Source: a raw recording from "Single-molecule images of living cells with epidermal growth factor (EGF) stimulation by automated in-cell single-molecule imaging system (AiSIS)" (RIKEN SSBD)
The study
The collection has one short movie per well from the inner 60 wells of a 96-well plate, apparently imaged in sequence on one day; 33 wells are available. In the group's paper on this system, serum-starved CHO-K1 (Chinese hamster ovary) cells expressing human EGFR-GFP were found, focused and imaged automatically, and a robot added EGF or mock solution.

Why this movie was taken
It is one routine recording of the series, from well C4 (inferred from the file name). Grey is EGFR-GFP in the basal plasma membrane, seen by TIRF with 488 nm light (label and optics inferred). A spot can be one receptor, a cluster or unresolved neighbours. The treatment is unknown: EGF (up to 60 nM in the paper) or mock. 'AD' in the file name may mean after addition; the delay is unknown, and no addition is recorded during the movie. 100 consecutive frames, 33 ms apart, 0 to 3.3 s; 512 x 512 pixels, 0.072 µm per pixel (37 µm across). Scaled to 8 bits, so brightness cannot be compared between movies and the brightest spots may be clipped; lightly smoothed, fixed contrast, no time binning or photobleaching correction.

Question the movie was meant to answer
How are EGFR-GFP spots distributed on the basal membrane, and how do their positions, number and brightness behave over 3.3 s?

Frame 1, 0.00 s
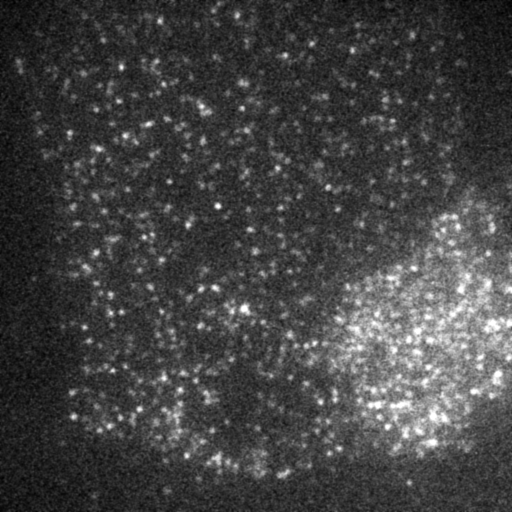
EGFR is a receptor tyrosine kinase that crosses the plasma membrane once and diffuses within it. In other work, EGF binding favours dimers in which one kinase activates its partner. The phosphorylated tails then recruit adaptors such as Grb2 and start Ras-ERK signalling, while receptors slow, cluster and enter clathrin-coated pits. CHO-K1 cells have little or no EGFR of their own, so the introduced EGFR-GFP reports most of the receptor present. This recording probes how receptors move, group and persist in the basal membrane over 3.3 s.

At least two cells appear to share the field. A broadly spread one carries hundreds of mostly separate receptor spots, scattered across its base and more crowded along its lower margin. Its neighbour holds receptors so densely that spots merge over a bright haze, probably because it expresses more EGFR-GFP, although closer contact with the glass or GFP just inside the cell could add to this. The spread cell's spots vary in brightness, which fits a mixture of single receptors, small clusters and unresolved neighbours. Some spots form short rows in the dense cell, perhaps along membrane folds or adhesions. One frame reveals neither mobility nor activation, and clusters alone cannot show that EGF was added, since unstimulated cells also have them.

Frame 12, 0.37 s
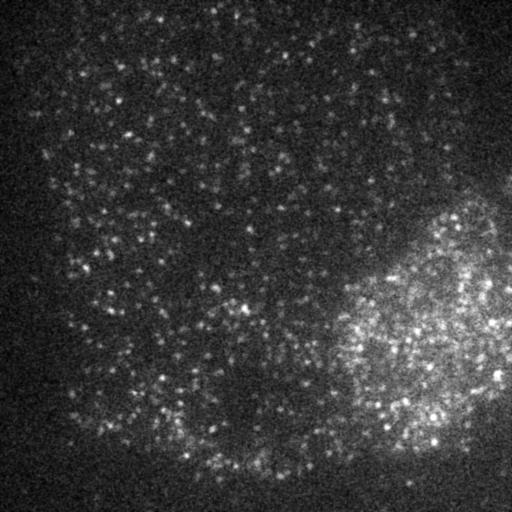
EGFR in the spread cell behaves as a mixed population: some receptor spots barely move in 0.37 s, while many others shift or vanish and new ones appear. The brightest spot in its lower-middle region and several scattered ones stay within about 0.1 µm, and the cell outlines hold, so drift is not rearranging them. The steady spots are probably clusters or receptors held by the cortical actin meshwork or in coated pits. Mobile receptors would diffuse a few tenths of a micrometre in this time, according to other work, making their identities uncertain among crowded neighbours.

Both cells dim gradually, most clearly in the dense cell's haze, which fits GFP photobleaching better than receptor loss, since endocytosis takes far longer. One bright, stationary central spot dims mainly after 0.30 s, possibly as one of several GFPs bleaches. The dense cell's conspicuous row largely breaks up, weakening the earlier suggestion of a fold or adhesion, although bleaching could contribute. None of this distinguishes EGF from mock treatment.

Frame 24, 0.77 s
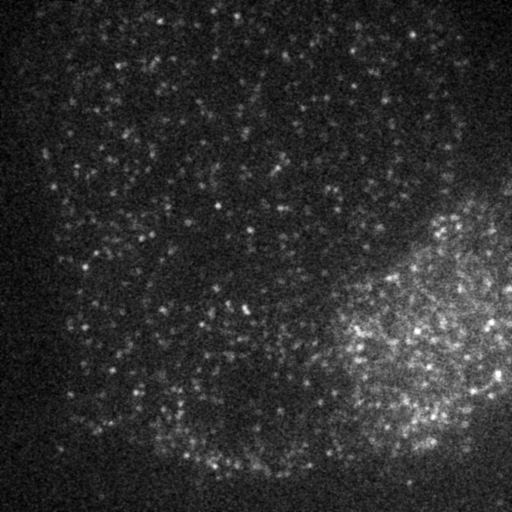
EGFR in both cells goes on showing two behaviours, and some receptor assemblies have now stayed put for about 0.4 s more. The spread cell's bright lower-middle spot, a group at the dense cell's upper tip and a very bright spot near its lower margin all hold within roughly 0.1 µm, while most fainter neighbours cannot be matched. That favours anchored or trapped receptors over chance overlaps of freely diffusing ones.

Two steady spots near the dense cell's lower edge fade in place, one after 0.50 s and the other after 0.63 s. This suits bleaching within small clusters, though a receptor leaving or blinking could look the same. The stationary central spot of the spread cell that dimmed earlier does the opposite: it recovers without moving and is back near its first brightness by 0.70-0.77 s. Irreversible bleaching cannot explain that dimming, so GFP blinking, or receptors leaving and re-entering the site, is more likely there. The dense cell's short marginal row persists, possibly along a membrane edge. Overall dimming continues, again most simply by bleaching, and says nothing about EGF.

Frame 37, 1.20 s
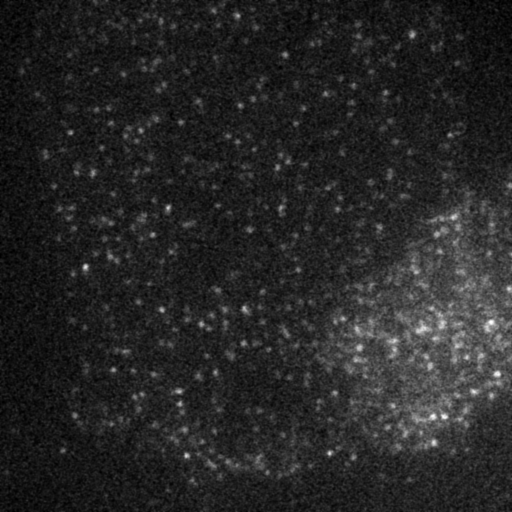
EGFR's slow and mobile receptors continue side by side, and the longest-lived assemblies have now stayed put for over a second. The spread cell's left-flank and lower-middle spots and a bright cluster inside the dense cell hold their positions, while most faint neighbours still cannot be matched. That suits anchored or trapped receptors beside a mobile pool.

Stationary does not mean constant. The dense cell's brightest marginal spot dims between 0.80 and 0.90 s but remains, as expected if some of its GFPs bleach. Along the same margin, the right member of a pair about 0.8 µm apart, already present at the start, spreads into a blurred patch at 0.83-0.97 s. At 1.00 s it becomes compact again at its old site, about half as bright again as before, and stays so to 1.20 s. A receptor may have wandered and been recaught, or another may have joined, though a recovering GFP would look similar. The spread cell's recovered central spot falls again, to about a third of its first brightness by 1.00 s. The group at the dense cell's upper tip keeps some members but rearranges, so it is not wholly rigid.

Fading of the dense cell's haze continues and still fits bleaching. Trapping occurs with or without ligand, so EGF treatment remains unresolved.

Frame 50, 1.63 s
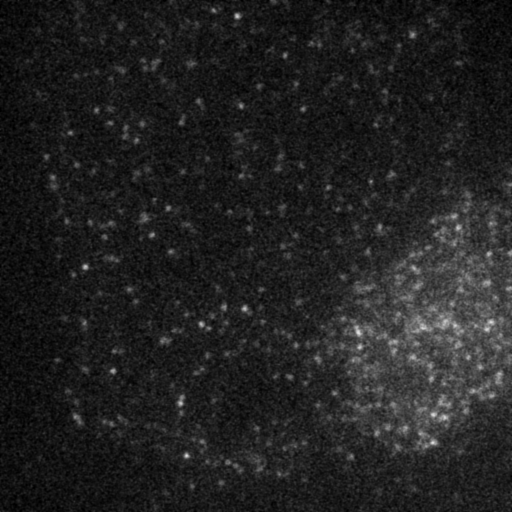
EGFR's stationary class is holding while the mobile pool keeps turning over, so some assemblies have now stayed put for about 1.6 s. The spread cell's left-flank and lower-middle spots keep their positions, as does the bright cluster inside the dense cell. Most faint spots still cannot be matched, and about half as many stand out in the spread cell as at the start, probably because their GFPs bleach.

On the dense cell's lower margin, the pair about 0.8 µm apart stays in place to 1.63 s. The right member has now stayed compact for over 0.6 s since it brightened, which is better explained by a trapped receptor or recovered GFP than by one passing through. Both dim by the end, the left one first and unevenly, as loss or blinking of a few GFPs would produce. The spread cell's central spot, steady at about a third of its first brightness since 1.00 s, loses most of what remains between 1.57 and 1.63 s. A sharp final drop after a long plateau is what bleaching of the last one or few GFPs would give, though departure is possible. These changes identify neither dimerization nor EGF treatment.

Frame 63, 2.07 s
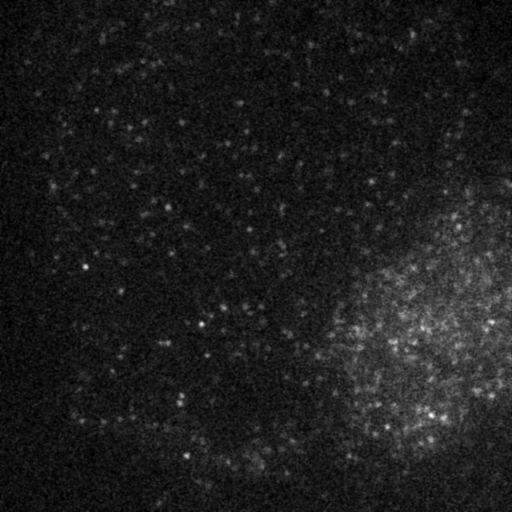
EGFR's trapped assemblies outlast the changes in their light output: several have now held position for about 2 s while most faint neighbours continue to turn over. The spread cell's left-flank spot and a second lower-middle spot remain in place. The site that was the lower-middle region's brightest at the start falls to less than half between 1.70 and 1.80 s, leaving two weak spots in place, as bleaching within a cluster would. Above the lower margin, one spot has held its site since the start, and a weak neighbour about 0.6 µm away brightens abruptly at 1.97 s, so this close pair is partly new.

The dense cell's marginal pair is the most informative. Both members looked weak at 1.63 s, yet they brighten in place by 1.77-1.87 s, and the left one stays strong to 2.07 s while the right one dims again. The earlier fading was therefore not simply irreversible bleaching. GFP blinking or receptors entering and leaving a confined site would both explain it, as could small axial movements of the membrane in the TIRF field.

A spot near the spread cell's upper edge declines in stages, by about a quarter near 1.73 s and by half again after 2.00 s, and a lower-left spot halves abruptly after 1.97 s. Such losses suit bleaching of one or a few GFPs, though departure remains possible. Neither tells us whether EGF was added.

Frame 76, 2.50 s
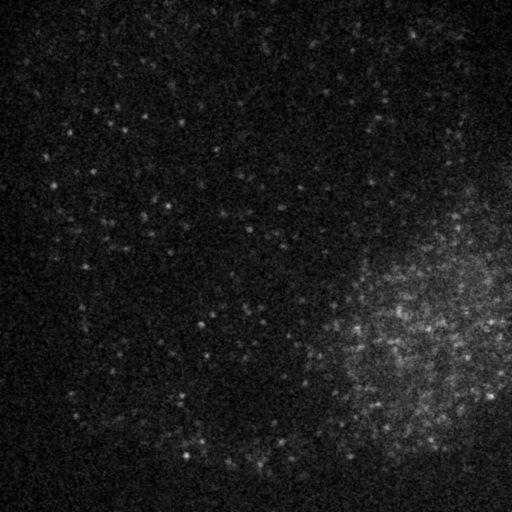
EGFR's trapped population persists, but its fluorescent content falls. In the spread cell, the left-flank spot halves between 2.17 and 2.27 s, yet a weaker spot stays in place to 2.50 s. Such stepwise partial loss suits a cluster losing some GFPs to bleaching. The lower member of the close pair above the lower margin has likewise dropped to about half by 2.13 s. The lower-middle spot only fluctuates within the range it has shown before, and the lower-margin spot holds.

In the dense cell, the marginal pair no longer behaves as a unit. The left member weakens from 2.27 s and cannot be detected by 2.47-2.50 s, whereas the right one dims to about half by 2.40 s but stays visible in place at 2.50 s. The unequal losses fit separate bleaching, blinking or departure at each site better than one local lifting of the membrane.

Near the spread cell's left edge, a spot stretched to about 1 µm along the edge at 2.10-2.23 s becomes compact and brighter from about 2.27 s. Two receptors may have converged, or one moving along the edge may have settled. Proximity alone does not show dimerization or EGF action.

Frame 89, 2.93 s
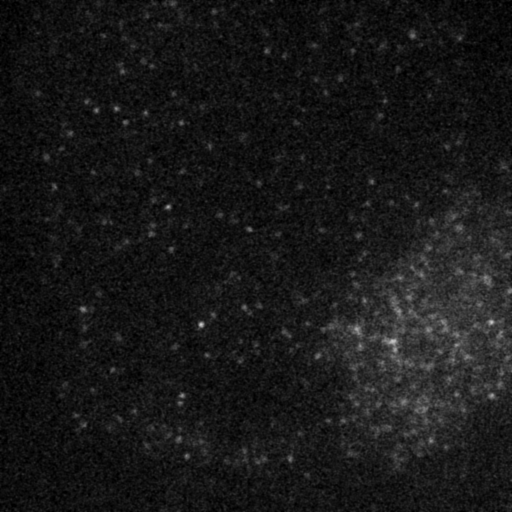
EGFR's trapped sites remain confined while their internal signal changes, and one of the longest-lived goes dark. The spread cell's left-flank site, already halved, fades further and is lost between 2.70 and 2.80 s, with no recovery by 2.93 s. Loss in stages without movement suits bleaching of its last few GFPs, though the receptors could have left. The lower-margin spot drops to about half at 2.80-2.83 s and persists in place, which again suits bleaching in a small cluster. The lower-middle spot is bright at 2.93 s without moving, so its fluctuations are reversible.

In the dense cell, the left member of the marginal pair returns to its old site at 2.53-2.57 s, nearly regains its former brightness at 2.60 s, and is lost again by 2.87 s. Its earlier disappearance was therefore not permanent bleaching of the whole site; blinking or recapture of a receptor would explain it. A compact inner cluster becomes a streak about 1 µm long by 2.67 s and largely fades by 2.93 s. Receptors probably disperse or are redistributed along a membrane feature, though crowded neighbours could produce the same shape. A site just over 2 µm away, already visible at 2.50 s, gradually strengthens, but transfer between the two cannot be traced. Neither change shows EGF-driven clustering or endocytosis.

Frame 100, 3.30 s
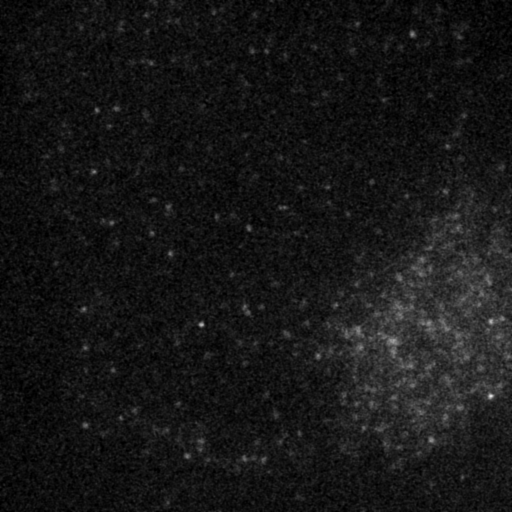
EGFR ends the movie still divided between confined assemblies and a mobile pool that mostly turns over too quickly to match, and light keeps being lost from both. The spread cell's lower-middle spot remains in place and its lower-margin spot survives at about half strength, so these sites have confined receptors for essentially all of the 3.3 s. The left-flank site stays dark.

The close pair above the spread cell's lower margin, steady since 2.93 s, breaks up at the end. The lower member fades to a weak trace by 3.20 s, when the upper one is still clear, and the upper one then disappears abruptly between 3.20 and 3.23 s and has not returned at 3.30 s. Bleaching of one or a few GFPs at each site is the simplest reading, although blinking or departure remains plausible.

In the dense cell, an inner cluster, seen as a short bar, becomes brightest at 3.17-3.20 s, then falls back to about its earlier level by 3.30 s, which suits transient crowding or blinking rather than stable clustering. Two other spots, one well inside and one at the lower margin, hold position throughout. Confinement is clear, but activation, endocytosis and EGF treatment remain unresolved.

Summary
EGFR diffuses in the plasma membrane, where binding, crowding or the actin cortex can hold it. At 0.00 s a spread CHO-K1 cell carries hundreds of mostly separate EGFR-GFP spots. Its neighbour holds receptors so densely that they merge into haze, probably through higher expression. Some assemblies stay within about 0.1 µm, while most faint spots move, vanish or appear within a few tenths of a second.

Trapped sites change brightness in place. The spread cell's central spot halves at 0.37 s, recovers by 0.77 s and is nearly gone by 1.63 s. The left member of the dense cell's marginal pair disappears by 2.50 s, returns by 2.60 s and is lost by 2.87 s, while the right member fades separately. The spread cell's left-flank site halves at about 2.2 s and is dark by about 2.8 s, and a lower-margin site halves at 2.80-2.83 s but persists.

By 3.30 s both cells are much dimmer. GFP bleaching explains this best; reversible changes also need blinking, receptor exchange or axial membrane movement.

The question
The movie answers much of it. At 0.00 s spots are scattered across the spread cell's base, crowded along its lower margin and merged in its neighbour. Over most of the spread cell, about 37% of spots still have a counterpart within 0.1 µm after 0.37 s, 27% after 0.77 s and 7% after 3.3 s; for the brightest fifth the values are 62%, 49% and 18%, and chance gives about 1% or less. These are losses by movement and bleaching together. Spots that can be followed for at least 0.33 s range from nearly immobile to about 0.1 µm²/s, a broad spread with no clear gap, and a few travel over 1 µm; faster receptors are under-counted. Detectable spots fall from about 440 to 110, mainly through probable bleaching; receptor number need not fall. Single receptors, dimers and clusters are not separated, and the treatment remains unresolved.

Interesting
1. About a quarter of the spots still visible in the spread cell at 3.30 s lie within 0.1 µm of one at 0.00 s, against about 3% by chance. In MCF-7 cells EGFR stayed immobile for only about 1 s at a time (PMC4648588), so these may be multi-receptor clusters or traps refilled by diffusing receptors. Persistence is clear, the cause uncertain, and stationary spots are easier to detect. Bleaching-step counts and FRAP at single sites, with clathrin or actin labelled, would test this.

2. At the dense cell's upper tip, receptors form a ring-like group about 1.5 µm across at 0.00 and 0.77 s, with two members still in place near the end. It could outline an adhesion or membrane fold, or be chance crowding. My confidence is low. Paxillin or actin labelling with a separate membrane dye would help.

3. The spread cell has a receptor-poor patch above its lower margin, with about a quarter as many spots during the first second as an equal area beside it. Membrane may sit farther from the glass there, or receptors may be excluded. The patch is clear, its cause unknown. A membrane dye or interference reflection would distinguish these.

